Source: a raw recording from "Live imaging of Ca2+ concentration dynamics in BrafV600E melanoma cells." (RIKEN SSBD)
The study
The authors ask what triggers Ca2+ transients in mouse tumour cells, used as a proxy for prostaglandin E2 secretion. Besides Ca2+ imaging, they film whole mice whose tumours carry luciferase reporters of promoter activity.

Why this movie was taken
It is one of several reporter recordings comparing parental tumours with knockouts. Anaesthetised mice, here in two rows of four, bear subcutaneous BrafV600E melanomas expressing Akaluc luciferase from a cAMP-response-element (CRE) promoter. Tumours are parental or Ptgs1/Ptgs2 (COX-1/COX-2) double knockout, 4 days after implantation; which tumour has which genotype is not recorded. The substrate AkaLumine was injected intraperitoneally before imaging (delay unknown), so light depends on substrate delivery and clearance as well as on reporter amount. Left: reflected light, grey. Right: bioluminescence of the same field, black through red and yellow to white. 45 frames, one every 60 s, 0 to 44.0 min by file timestamps; pixel size unknown. Enlarged 2x, one fixed contrast per panel (gamma 0.6 left, 0.5 right). Cells are not resolved; isolated specks are camera noise.

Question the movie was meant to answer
How much light do the parental and Ptgs1/2-knockout CRE-reporter tumours give, and how does it vary between sites and over the recording?

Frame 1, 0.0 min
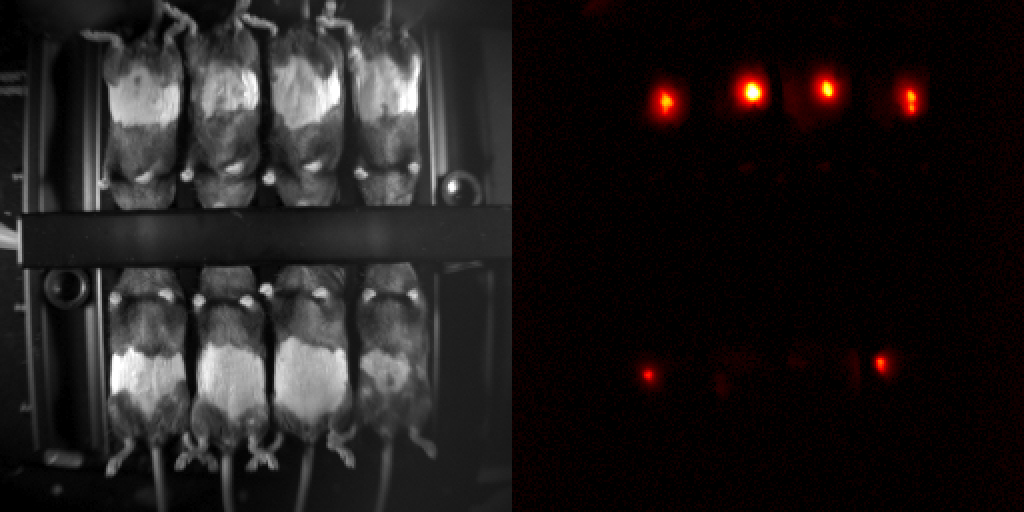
Each anaesthetised mouse lies with its nose at the central bar, and its melanoma cells, four days after implantation, report their own cAMP signalling. In other work, Ptgs1 and Ptgs2 (COX-1 and COX-2) convert arachidonic acid into the precursor of PGE2. PGE2 acts on Gs-coupled EP2/EP4 receptors, raising cAMP, and PKA then phosphorylates CREB, which drives CRE promoters, here producing Akaluc. Akaluc oxidises AkaLumine using ATP and oxygen, giving near-infrared light that escapes through skin. Comparing parental with knockout tumours asks whether tumour-made PGE2 sustains this promoter, though host cells can still supply PGE2 and other Gs ligands also raise cAMP.

Substrate has already reached the tumours: all four upper mice emit from compact foci within the shaved skin. The second is strongest, and the fourth has two adjoining peaks, probably two clusters of reporter cells. In the lower row only the end mice have clear, weaker foci; the middle two show only faint haze. Dim flanks and ears are probably scattered tumour light or background. The rows may reflect genotype, but the record does not say, and cell number, perfusion, depth or injection timing could also separate them. One frame cannot show whether emission is rising or falling.

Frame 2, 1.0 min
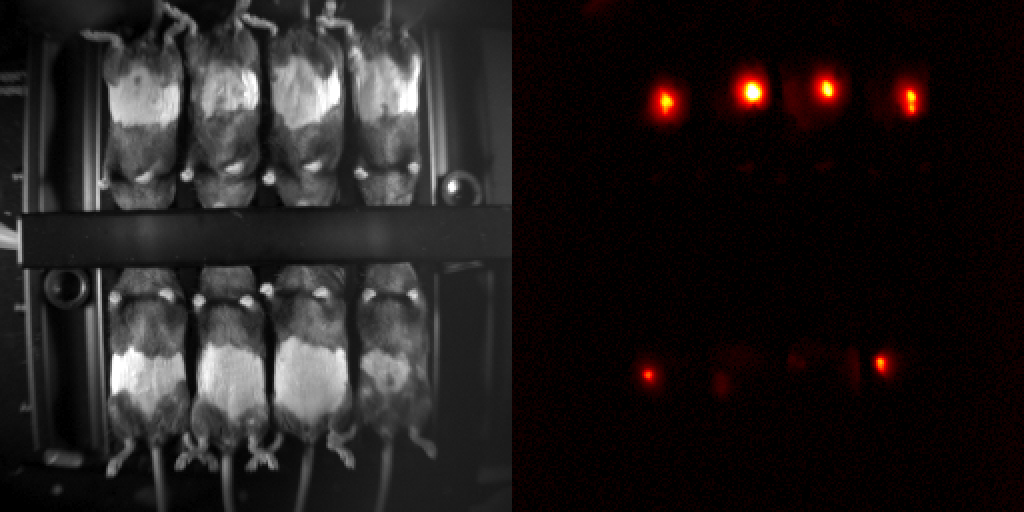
The tumours are loading with AkaLumine: within this minute every focus brightens in the same direction. The upper tumours gain about a fifth to a third, although the second is underestimated because its core is saturated. The two clear lower tumours gain about half, and the weak patches on the two middle lower mice more than double. These steps are many times larger than frame-to-frame fluctuation, so the rise is real.

New reporter is an unlikely cause, because a CREB-driven change must pass through transcription, translation and folding. In a CRE-luciferase cell line, a drug that raises cAMP took about four hours to bring light to its maximum (PMC9602552). A shared rise across separate animals fits substrate moving from the peritoneum through blood into tissue and meeting Akaluc already made.

The order of the clear sites is unchanged, but the weaker ones gain proportionally more, so the tumours probably sit at different points of the same loading process. The two peaks in the fourth upper tumour stay in place, as expected for fixed clusters of cells.

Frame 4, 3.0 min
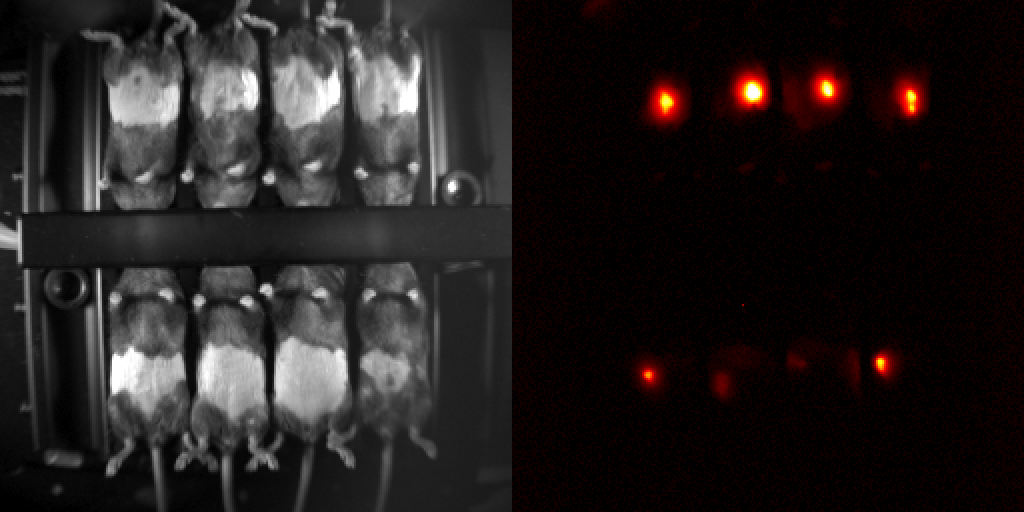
The tumours are still gaining light quickly as AkaLumine reaches them. Over these two minutes the first and fourth upper tumours gain almost a third and the third about a fifth, while the second gains at least a tenth around its saturated core. The two end tumours of the lower row gain nearly half. AkaLumine supply therefore probably still limits emission from existing Akaluc, and present brightness should not yet be read as promoter activity.

The middle lower mice each carry a dim patch on the same flank as their row-mates' tumours, and both patches more than double again. These are probably implants whose substrate is arriving late, although few reporter cells or low CRE activity could also keep them weak. The strip on the third lower mouse faces its neighbour's bright tumour and brightens along with it, so it is probably light from that tumour falling on its shaved skin. The ears lie far from any tumour; reflected light or weak AkaLumine-dependent background could both explain their faint glow.

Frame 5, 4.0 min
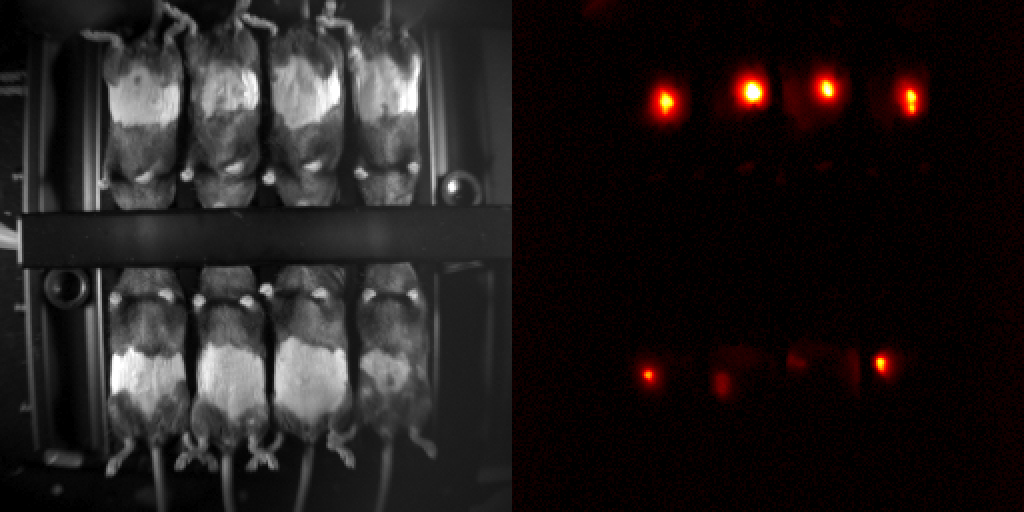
The tumours are still loading with AkaLumine, now at a slowing pace. In this minute the first upper tumour and the right-hand lower one each gain about 9%, and the third and fourth upper and the left-hand lower about 5%. The rim of the saturated second upper tumour hardly rises, so substrate supply there may already be close to balance with consumption and clearance.

The two weak middle lower implants behave differently and still gain about 40% within the minute. A gain this steep while their neighbours slow is the pattern expected if AkaLumine reaches these tumours later, through slower uptake from the peritoneum or poorer perfusion, rather than if they simply hold fewer reporter cells.

The fur over the second upper mouse's neck and shoulders shades differently from 3 min, probably because a breath was caught at another phase. Its tumour stays in place, so the movement does not disturb the light measurement.

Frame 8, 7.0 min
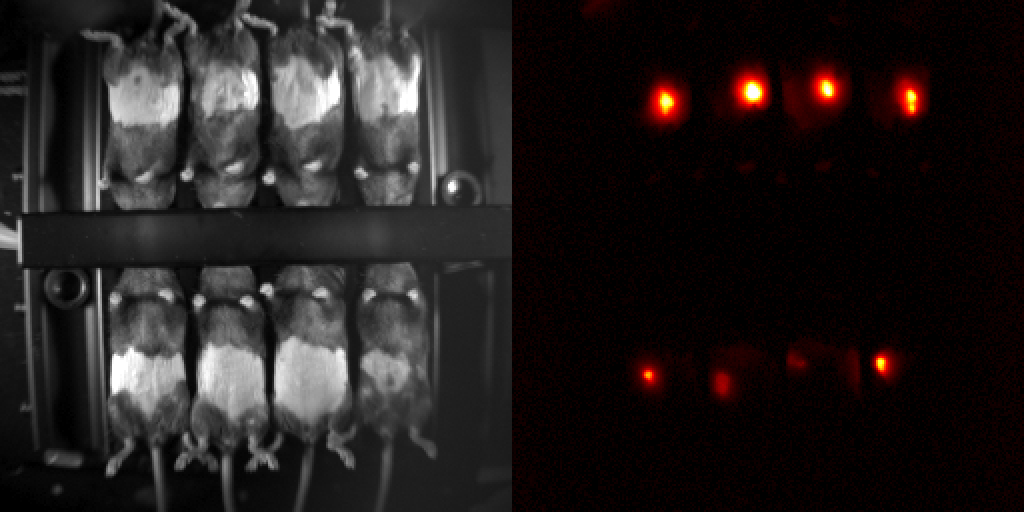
The tumours are approaching their maximum, but not together. Over these three minutes the first upper tumour and the right-hand lower one gain about 13%, and the third and fourth upper and the left-hand lower 6 to 8%. The rim around the second upper tumour's saturated core has stopped rising and dips by about 3%, so AkaLumine clearance and consumption probably already match or exceed delivery there.

The second lower implant nearly doubles and the third gains almost half. Relative to the left-hand lower tumour, the second rises from about a quarter of its light to two fifths. The weak implants are therefore closing the gap, so late substrate arrival explains part of their initial weakness, although fewer cells, poorer perfusion or lower CRE activity may still limit them.

The haze on the third upper mouse's flank lies beside the second upper tumour and, like that tumour's rim, hardly changes while the third mouse's own tumour still brightens. The strip on the third lower mouse rises in step with the tumour it faces. Both fit light from a neighbour falling on shaved skin better than substrate background.

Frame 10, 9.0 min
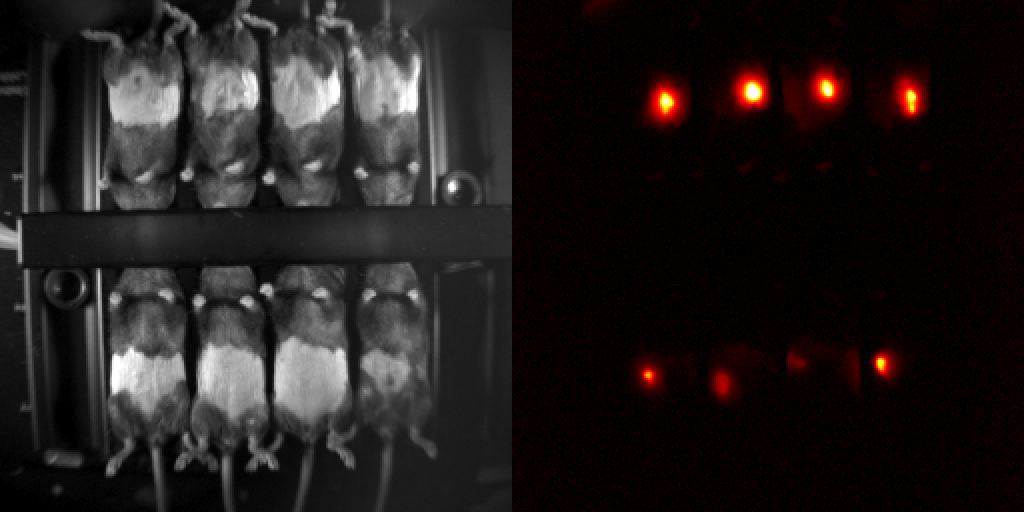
The tumours reach the turning point between substrate loading and clearance, and they reach it at different times. The second upper tumour is already fading: its unsaturated rim loses about a tenth in these two minutes. The third upper tumour and both end tumours of the lower row slip by about 3%, the fourth upper tumour is level, and the first still gains slightly. The second lower implant continues to load, gaining about a quarter, and the third gains about a tenth.

AkaLumine loss through clearance and consumption has therefore probably overtaken delivery in some animals but not in others. Light near its maximum does not mean that Akaluc is saturated with substrate; each tumour's peak is set by both its local AkaLumine supply and its enzyme. Because the peaks fall at different times, comparing the tumours in any one frame mixes CRE activity with substrate timing.

The mice keep their posture and the tumours stay in place, so these opposite changes are not caused by movement.

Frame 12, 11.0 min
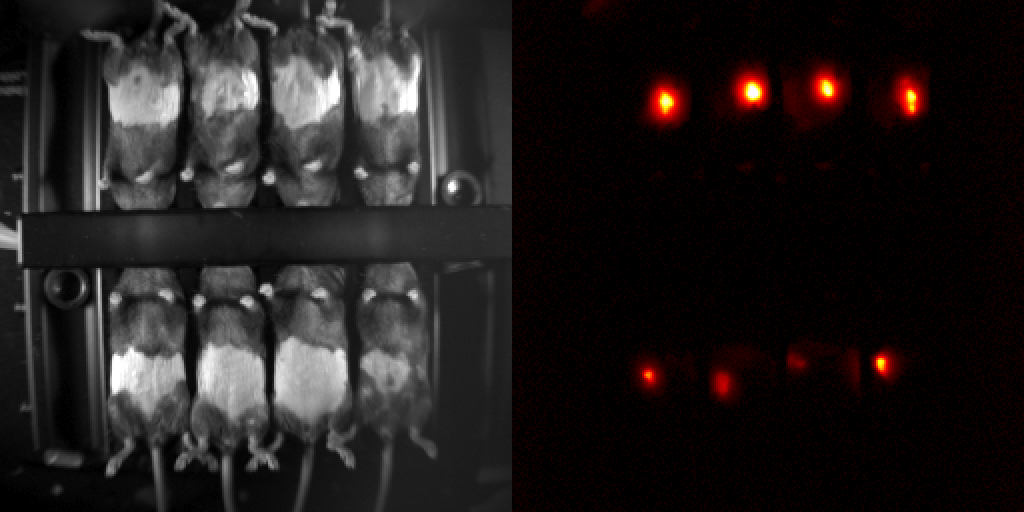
Most tumours have now passed their maximum and are losing light together. Over these two minutes the rim of the second upper tumour falls by about 13%, the left-hand lower tumour by about as much, and the third and fourth upper and right-hand lower tumours by 6 to 7%. The first upper tumour slips by only about 2%. AkaLumine clearance and consumption now probably outpace delivery. In other work, Akaluc light after intraperitoneal AkaLumine peaked about five minutes after injection and then dropped rapidly (PMC8803776), so this course fits substrate kinetics.

The two middle lower implants still gain 7 to 9%, so their loading continues while their neighbours fade. In the fourth upper tumour a faint third peak begins to separate on the tail side of the two established ones. It may be another cluster of reporter cells that substrate reaches later.

Because the animals are in different phases, the differences between sites still do not reveal whether COX loss lowers cAMP signalling.

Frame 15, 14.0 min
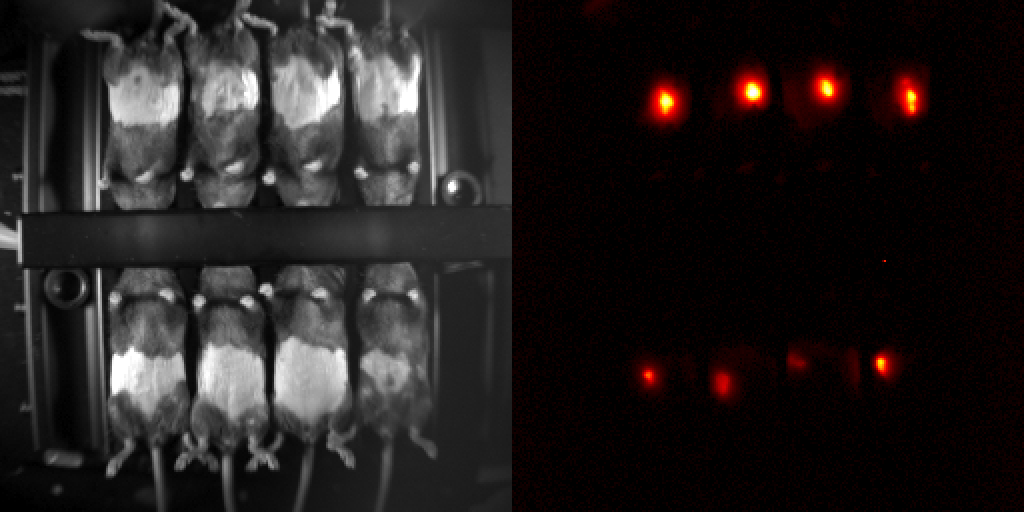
Most tumours decline clearly over these three minutes. The second upper and left-hand lower tumours lose about a fifth of their light, the right-hand lower and third upper tumours 12 to 14%, the fourth upper about 8%, and the first upper only about 4%. The two middle lower implants still gain about 12%.

The divergence shows that each tumour follows its own course rather than one common time course. Differences in injection time, uptake from the peritoneum or perfusion would shift the balance of AkaLumine delivery and clearance in this way. Loss of Akaluc protein is a less likely cause of the fast falls: in other work, firefly luciferase activity in cells had a half-life of about two hours or longer (PMC5117186), whereas the second upper tumour is losing 6 to 8% per minute. A drop in CRE activity would be masked by the enzyme already made.

The fourth upper tumour's third peak, toward the tail, strengthens by about a fifth while its main peaks fade. The mouse does not shift, so late substrate arrival at a separate cell cluster explains this better than posture.

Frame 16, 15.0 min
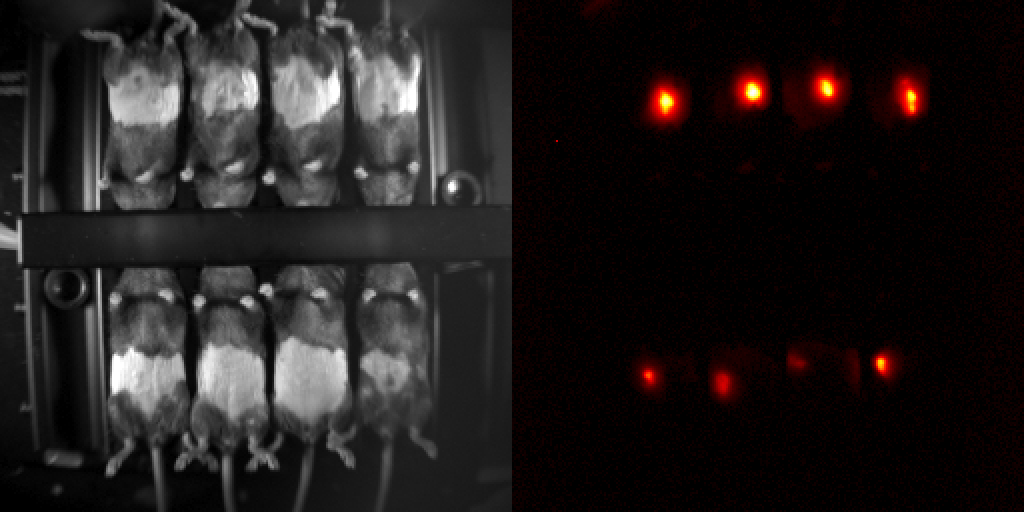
The tumours continue to lose light at unequal rates. In this single minute the second upper tumour falls by about 8%, the third and fourth upper and right-hand lower tumours by 4 to 5%, and the first upper hardly at all. AkaLumine clearance and consumption probably exceed delivery in most animals by now.

The second lower implant is the exception and has become a distinct focus. From faint haze at the start it has reached about nine tenths of the left-hand lower tumour's total light, spread over a broader glow with less than half its peak brightness. Slower AkaLumine delivery therefore explains much of its initial weakness. The broad glow could come from deeper or more dispersed reporter cells, so peak brightness alone would understate its output. The third lower implant has also grown from barely visible haze into a small focus, but remains the weakest.

The first lower mouse's shoulder fur shades differently from 14 min, probably from breathing, while its tumour stays in place.

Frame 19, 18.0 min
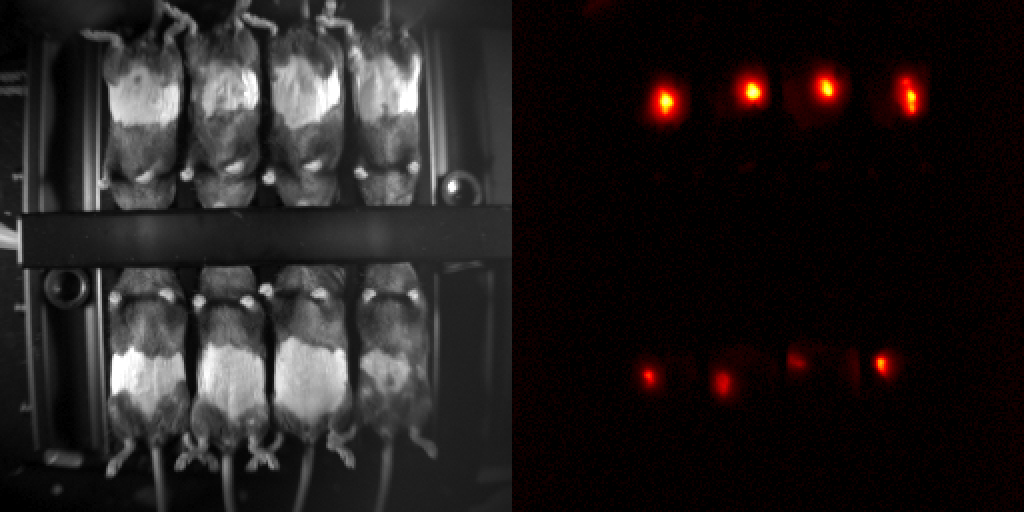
The tumours are fading plainly, by different amounts. Over these three minutes the second upper tumour loses about a fifth of its light, the right-hand lower about 17%, the left-hand lower about 13%, and the first and third upper 8 to 9%. AkaLumine clearance and consumption probably outpace delivery in all of these animals; falling ATP or oxygen, or slow Akaluc loss, could contribute.

The second upper tumour, the clear leader at the start, is now matched by the first in total light, although its peak is still slightly higher. Their order therefore depends on when they are compared, a warning against reading it as CRE activity. The second lower implant has stopped gaining and now roughly equals the left-hand lower tumour in total light. The large gap to the third lower implant persists.

The fourth upper tumour loses only about 4% overall, because its third peak, toward the tail, is markedly stronger than at 15 min. The mouse has not shifted, so this is probably a separate cell cluster reached late by substrate.

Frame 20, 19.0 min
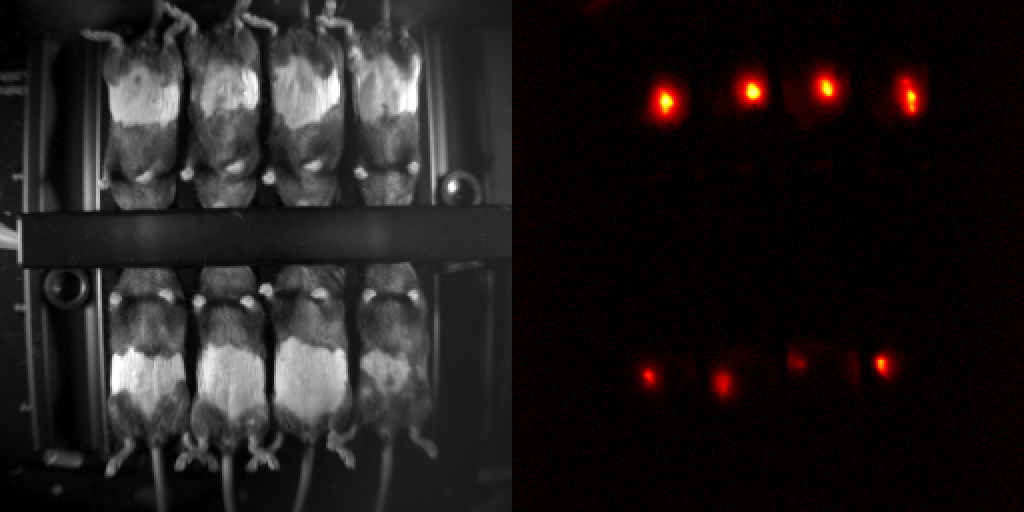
The tumours keep losing light over this minute. The second upper tumour falls by about 6%, the third upper by 4% and the right-hand lower by 3%, whereas the first upper loses only about 1%. The first upper tumour is therefore now slightly ahead of the second in total light. AkaLumine clearance and consumption probably still exceed delivery. The second lower implant does not share the fall, as expected if its substrate arrived later.

The fourth upper tumour's peak toward the tail persists, though it is weaker than a minute earlier. Such flicker in a lasting feature could come from breathing that changes how much of a cell cluster at the body's edge is exposed.

The first lower mouse's shoulder fur again shades differently while its tumour stays in place, probably because the chest was caught at another phase of breathing. The third lower implant remains weak, and none of this helps to assign genotype.

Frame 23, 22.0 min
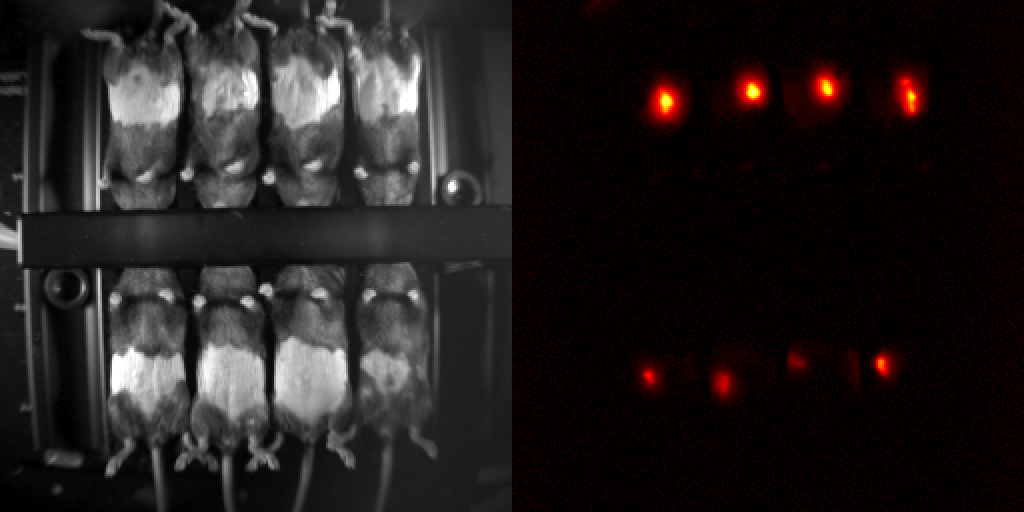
The tumours lose more light over these three minutes: about 12% at the second upper and both end lower tumours, and 5 to 7% at the other upper tumours. The second lower implant has turned as well and is falling by a similar amount. AkaLumine clearance and consumption now probably exceed delivery even where loading was slow. The third lower implant, in contrast, keeps its light.

The haze on the third upper mouse's flank has fallen in proportion to the second upper tumour beside it, by about 12% in this interval and by more than half since 7 min. It does not follow the third mouse's own, slower-fading tumour. The flank strip of the third lower mouse likewise fades with the tumour it faces, and even a surface beyond the mice dims with the tumours' total light. These glows are therefore mainly reflected or scattered tumour light. The ears follow the same course and are probably lit in the same way, although a small substrate-dependent background is not excluded.

The first upper tumour now exceeds the second in total light by about a tenth.

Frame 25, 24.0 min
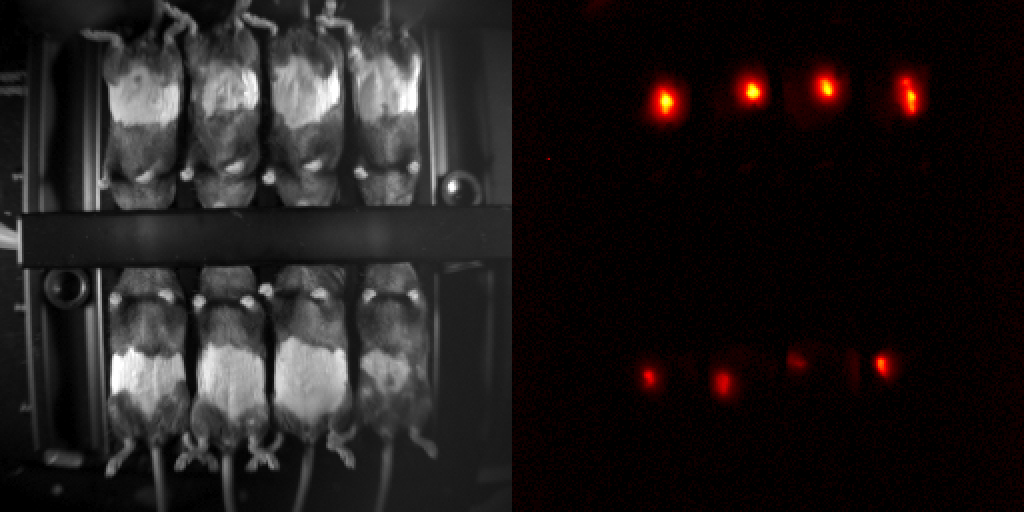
Most tumours continue their gradual decline, at a slower pace than before 20 min. Over these two minutes the second upper tumour loses about 9%, the third upper 6%, the right-hand lower 4% and the first upper 3%. AkaLumine delivery therefore probably still falls short of clearance and consumption; a weaker CRE promoter would lower light only as fast as existing Akaluc is lost.

The fourth upper tumour keeps its total light, with its third peak toward the tail holding while the older peaks stay level. The second and third lower implants vary by about 10% in opposite directions, which is no more than the flicker these two weaker sites show between single frames.

The third lower implant's focus is cut off sharply at the flank edge facing its neighbour, so small breathing movements could hide or expose part of it. The gap between this implant and the other tumours persists, with its cause and genotype still unknown.

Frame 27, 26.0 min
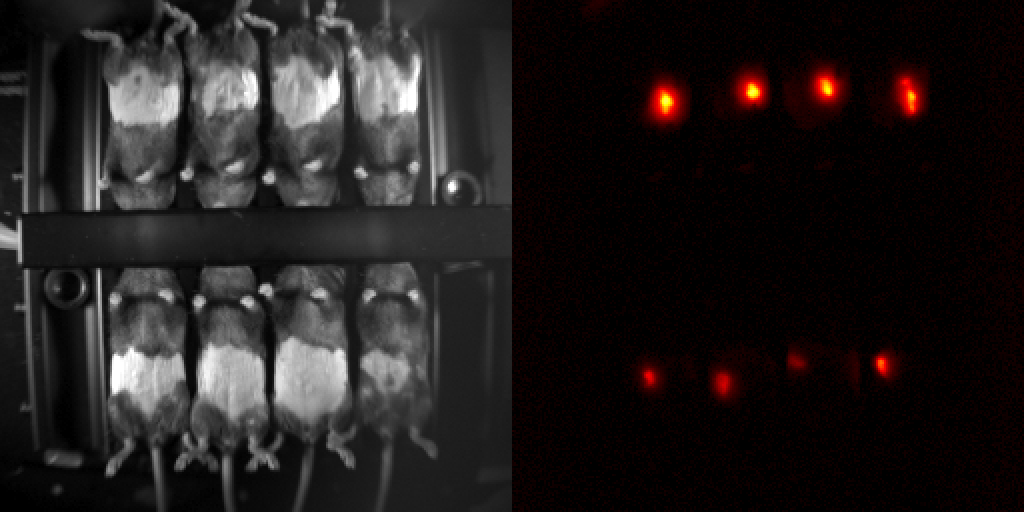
The tumours keep losing light over these two minutes: about 13% at the fourth upper and right-hand lower tumours, 7% at the second upper, 5% at the third upper and 3% at the first. The second lower implant also falls, within its larger frame-to-frame flicker. AkaLumine clearance and consumption probably exceed delivery at nearly every site.

The third lower implant does not share this loss. It has kept roughly the same light since about 14 min while the other tumours have dropped by a fifth to a half, or only slightly in the case of the second lower one. It loaded late and is holding late, as expected if AkaLumine enters and leaves its tissue slowly. Its output is still far below the rest, so few reporter cells, depth, partial hiding at the flank edge, poor perfusion or low CRE activity must also contribute.

The ears are barely above noise, as expected if they mainly reflect the fading tumours. The mice hardly move.

